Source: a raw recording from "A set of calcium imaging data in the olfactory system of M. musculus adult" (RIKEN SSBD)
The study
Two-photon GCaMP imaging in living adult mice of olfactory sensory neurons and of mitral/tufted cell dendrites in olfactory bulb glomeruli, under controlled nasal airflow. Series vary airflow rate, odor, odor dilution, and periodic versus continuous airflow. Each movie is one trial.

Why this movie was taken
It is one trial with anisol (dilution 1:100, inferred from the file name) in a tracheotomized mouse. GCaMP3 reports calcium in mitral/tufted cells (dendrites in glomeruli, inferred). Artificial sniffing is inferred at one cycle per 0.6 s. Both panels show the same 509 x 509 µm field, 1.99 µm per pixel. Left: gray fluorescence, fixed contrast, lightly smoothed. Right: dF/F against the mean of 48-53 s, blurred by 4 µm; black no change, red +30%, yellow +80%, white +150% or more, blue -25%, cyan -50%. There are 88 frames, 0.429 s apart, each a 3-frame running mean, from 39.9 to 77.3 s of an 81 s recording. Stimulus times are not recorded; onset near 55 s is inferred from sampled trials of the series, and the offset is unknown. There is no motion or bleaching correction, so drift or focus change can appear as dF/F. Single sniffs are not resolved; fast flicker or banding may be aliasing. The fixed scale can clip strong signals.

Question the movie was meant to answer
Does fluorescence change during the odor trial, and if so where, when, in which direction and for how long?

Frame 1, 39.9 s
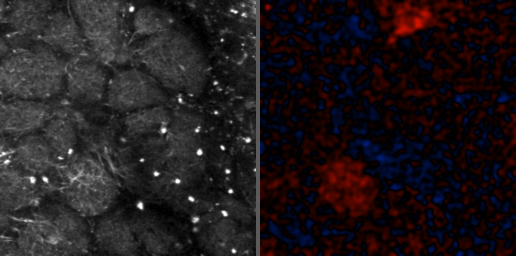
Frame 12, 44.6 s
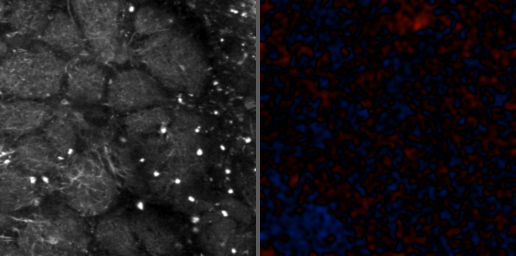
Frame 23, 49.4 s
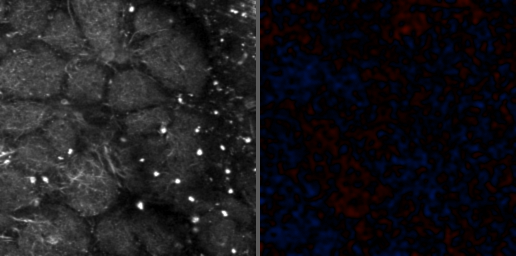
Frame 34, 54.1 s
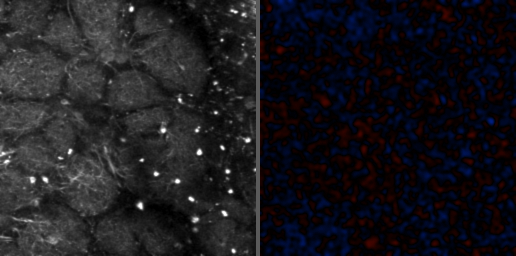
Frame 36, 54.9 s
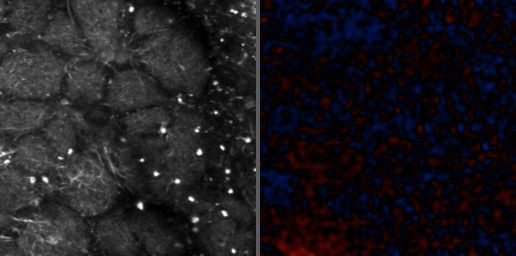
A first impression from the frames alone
Anisol silences a rhythmic, probably airflow-driven glomerulus and reduces its ripple, both reversibly. Seen: before odor this glomerulus ripples about every 1.5 s. It is not excited at onset, falls after about 57 s to -13 to -17% for roughly 10 s, has its ripple cut to about a third, and regains the ripple by 72-75 s. Established: a 0.6 s cycle sampled every 0.429 s aliases near 1.5 s. Inference: loss of both mean calcium and ripple means the odor removed ongoing airflow-locked drive, through reduced receptor-neuron output (inverse agonism or antagonism) or inhibition of the terminals or tufts. The delay of about 1.5-2 s after excitation of other glomeruli fits recruited inhibition, but calcium decay could also conceal an earlier stop.

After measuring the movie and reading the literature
Anisole quiets one sniff-driven glomerulus in olfactory bulb
In one trial the odor anisole excited 17 of 18 measured relay units (glomeruli) in a mouse's olfactory bulb, while the remaining one, whose activity before the odor probably followed the air drawn through the nose, fell about a fifth below rest and lost roughly half to 60% of its visible rhythm for about ten seconds, then regained both.

What cannot be tested comes first: there is one trial, no blank-air or repeat movie, no sniff record and no imaging of the incoming axons. Cause is therefore open.

Mitral and tufted cell dendrites fill each glomerulus, and air was probably drawn through this tracheotomized mouse's nose every 0.6 s. Of 18 glomeruli measured, 17 brighten at 55.4-55.8 s. The round, branched one left of centre does not. It falls to about -21% and recovers. Averaged over 59-66 s it is the only sizeable area below -10%, although G10 and a dendrite bundle also dip below baseline later.

Before odor, three glomeruli ripple clearly at 0.66 Hz. In this one the ripple falls from 3.4 to 1.3% and returns to 4%; in the other two it rises. Relative to the lowered fluorescence the loss is about half, and total fluctuation falls less (0.55x).

The movie is too slow to see sniffs. Because rows are scanned in turn, a fast rhythm and a real slow one shift phase down a glomerulus in opposite directions. All three rhythmic glomeruli fit the fast, aliased case before odor, and injected rhythms show that the test separates the two. Several weaker or later measurements do not fit (G13, G15, and G9 after odor), and the target's own residual ripple during odor is too steep. The aliasing inference is supported, not proved.

Could processing have produced this? The ripple's frequency is shaped by slow sampling, and the 3-frame mean shrinks it to about 19%, so a change in rate or jitter could mimic part of its loss. Averaging and spilled light also blur the delay. They cannot turn a rise into a 21% fall within one outline. Motion correction leaves the result unchanged; clipping and photon noise do not explain it. A small focus change cannot be excluded.

The simplest reading is that odor reduced airflow-locked drive to this glomerulus. The fall lags excitation by 1.2-2.1 s, which favours recruited inhibition. Recovery is detected one frame before the excited glomeruli decline, so it does not lag, which gives no support to inhibition that outlasts them. Published suppression often accompanies reduced glutamate (PMC8059884).

Odor-suppressed glomeruli are known (PMC8059884, PMC11908152), as is airflow-driven baseline (PMC13116878). What remains is the two measured together in one glomerulus. The probable source, Iwata 2017, could not be opened and may already show it.

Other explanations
1) Drift or focus: lateral drift of up to 0.44 px coincides with odor, and bright puncta fall up to 4.9%. After motion correction the target is unchanged (-22.4% against -22.5%; ripple 3.38, 1.29, 3.95). A focus change cannot be corrected but should not follow one outline; about 3%. 2) Bleaching: against it, recovery. 3) Clipping: no saturated pixels in the target; the gray panel's unknown black level and contrast make the percentage approximate. 4) True slow rhythm: disfavoured for the target, about 7%. Against my reading, the phase test is not uniform: G9 after odor (+0.003), G13 before and after (+0.051, +0.098), and G15 (near 0, scattered) do not fit; most have weak or noisy ripple. The target's remaining ripple during odor gives -0.101, too steep, from two blocks. 5) Phase jitter or altered rate rather than lost amplitude: within odor the phase stays within about 0.1 cycle of baseline, but the strong frame-average filter and the smaller fall in SD keep this open, about 15%. 6) Spilled light and calcium decay hide an immediate stop: subtraction moves the start to 56.4 s; about 30% that the true lag is under 0.6 s. 7) Weaker airflow for all: against it, ripple rises in G3 and G9; two weakly rhythmic ones fall slightly (G6 0.91x, G14 0.81x); about 5%. 8) A slow drop unrelated to odor: its timing fits the odor, but one trial without a blank cannot exclude it; about 5%.

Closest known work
Nearest opened: PMC8059884 (passages), glutamate and calcium in M/T glomeruli. Same: odor suppression of M/T glomeruli (calcium, 1.8% of glomerulus-odor pairs anesthetized, 21% awake), often with a glutamate fall. Differs: no baseline airflow rhythm measured with suppression in the passages read. PMC11908152 (passages): excited and suppressed M/T glomeruli in one field; awake, no ripple measure in the passages read. PMC13116878 (passages): airflow contributes to glomerulus-specific baseline; not odor suppression. PMC7378796 (passages): sniff-locking of receptor and output neurons. PMC3027679 (passages): rat mitral units follow imposed clean airflow; odor patterns include suppressive and no-activity types. PMC7335155 (passages): antagonism between odors in receptor neurons. Not openable: PMC6474342 (Economo 2016) and PMC7443284. PMC5179112: no matching passage. Left as new: only the joint measurement of mean and airflow ripple in one suppressed glomerulus, with the source paper unread.

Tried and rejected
Tests: drift and motion correction, puncta for focus, split-half noise, stray-light subtraction, pre-odor windows, suppression and ripple maps, disjoint-block phase test with injected rhythms, threshold timing. Rejected: the first phase intervals, too narrow because blocks overlapped; replaced by a check. Fitted off-times near 67.35 s were dropped: several have a decay constant at zero and G15 did not converge. The earlier statement that recovery precedes the decline by 0.9 s is withdrawn. Rhythm loss was not general: the bottom-left glomerulus (G9) falls after odor offset (-18%) with ripple 0.85% at 69.5-73.2 s, then 2.15%, a brief second case in the same direction.

